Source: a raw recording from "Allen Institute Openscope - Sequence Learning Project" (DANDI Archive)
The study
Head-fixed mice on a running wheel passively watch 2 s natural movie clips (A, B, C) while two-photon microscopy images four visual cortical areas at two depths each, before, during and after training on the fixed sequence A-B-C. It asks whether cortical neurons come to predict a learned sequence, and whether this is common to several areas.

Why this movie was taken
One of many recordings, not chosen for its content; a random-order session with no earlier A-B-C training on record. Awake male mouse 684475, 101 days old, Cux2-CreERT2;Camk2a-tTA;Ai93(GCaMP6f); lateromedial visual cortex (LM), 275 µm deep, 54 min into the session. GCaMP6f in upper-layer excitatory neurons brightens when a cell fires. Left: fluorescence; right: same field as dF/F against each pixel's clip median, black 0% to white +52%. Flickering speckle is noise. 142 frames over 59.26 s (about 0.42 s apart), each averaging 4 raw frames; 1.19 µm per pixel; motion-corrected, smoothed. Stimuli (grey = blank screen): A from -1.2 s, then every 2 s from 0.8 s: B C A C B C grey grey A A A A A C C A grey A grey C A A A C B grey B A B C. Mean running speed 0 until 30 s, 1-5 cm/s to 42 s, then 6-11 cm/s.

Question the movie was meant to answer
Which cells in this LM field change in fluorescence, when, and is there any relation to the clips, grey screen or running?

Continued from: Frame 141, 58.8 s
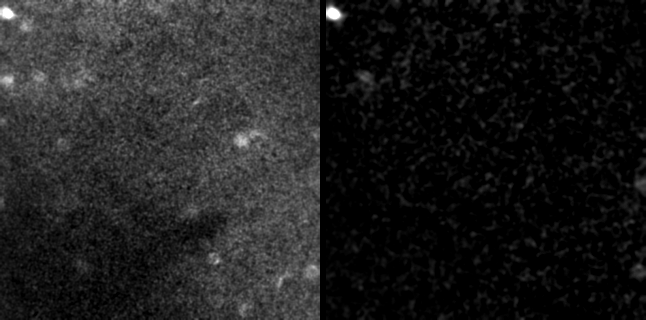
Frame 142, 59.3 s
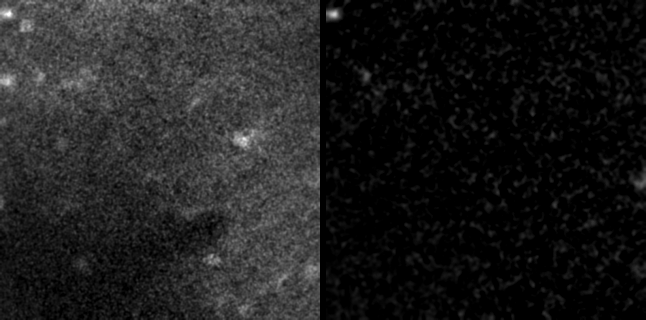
The upper-left corner neuron has probably stopped its strong firing and is clearing calcium as C replaces B. Its soma falls from far above its median at 58.8 s to moderately raised at 59.3 s, about 0.4 s into C. Its burst in B at 10.1 s was much shorter and had already decayed before that B ended, so the end of the clip is not what stops it. Its burst late in C at 12.2-12.6 s shows that B is not required. Tissue movement may exaggerate this fall, because the soma flattens while the central-right pair and the lower-right process blur.

No new group lights up, and the left-edge neuron stays near its median. This does not refute its C response, since its earlier strong rises were seen 0.6-0.7 s into C and the movie stops just short of that. A right-edge soma stays weakly raised across the clip change. Running therefore still brings no sustained population-wide rise, and the suggested C, B and late-A links remain based on only a few unreliable repeats.

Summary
Upper-layer excitatory neurons in LM receive visual input, much of it through V1, and local and state-related signals. Their spikes admit calcium, which GCaMP6f reports as bursts blurred by slow clearance. Activity stayed sparse throughout. While the mouse was still, single cells fired in turn: a lower-edge cell at 0.0 s, dendrites from an unseen soma at 2.9-3.4 s, an upper-left corner cell at 10.1 and 12.2-12.6 s, and others during repeated A. Two neurons burst together at 24.8 and 26.9 s, filling branching dendrites that faded before the somata. A left-edge neuron rose weakly early in C at 27.3 s and strongly at 29.4 s. In the period when running began, several somata rose together (31.1-31.5 s). During running, C was accompanied by several active cells at 39.5-40.3 and 47.5-48.3 s, a right-edge cell fired late in successive As (42.4, 44.1, 46.2 s), and others fired during grey (33.6, 37.4, 52.1 s). The corner cell burst again from 58.0 s and was declining at 59.3 s. Running brought no sustained, population-wide rise.

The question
The movie answers partly. It shows clearly that scattered cells change briefly, but stimulus links remain tentative. The best is the left-edge neuron, which missed the first three Cs and then rose 0.5-0.7 s into the next four (27.3 weakly, 29.4, 39.5, 47.5 s); 59.3 s comes too early to test it again. Next is the right-edge cell, 1.3-1.6 s into four As (42.4, 44.1, 46.2, 56.3 s), but it also fired in C (47.5 s) and late in B (54.6, 58.4 s). In another recording of this field six days later, with the mouse still, it rose only weakly, so running may amplify it. The corner cell rose 1.1-1.3 s into three of five Bs (10.1, 50.0, 58.0 s), but also late in C (12.2-12.6, 48.3 s). Shuffling clip labels makes these alignments uncommon for each cell alone, but not once many cells and clips are tried. Grey does not silence the network. Running is not needed for the C response, since two rises preceded recorded running, but it may raise gain; order, time and small focal shifts are confounded with it. Learned prediction cannot be assessed.

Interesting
1. Two neurons burst nearly together twice, with calcium in their dendrites (24.8, 26.9 s). They may share input or be coupled, directly or through other cells. I am confident of the joint bursts, but not of the cause. Long spontaneous recordings could test their correlation; paired patch-clamp could test for a synapse.

2. The pair's somata cleared calcium more slowly after the second burst (27.7 s) than the first (25.6 s). More spikes, later spikes or leftover calcium could explain this. I am fairly sure of the difference, but unsure of its cause because the display saturates. Unsaturated imaging with simultaneous cell-attached recording could count the spikes.

3. Different cells peaked in similar order during two Cs: the left-edge neuron first, then the left soma and compact cell (39.5-39.9, 47.5-48.3 s), with weak rises of the compact cell in two earlier Cs (7.6, 30.3 s). Successive clip features may recruit them. My confidence is low, because repeats are few, the compact cell also burst in grey (33.6 s), and running-related movement could recur. Many C repeats, with fast volumetric imaging and a calcium-insensitive reference label, could separate these explanations.

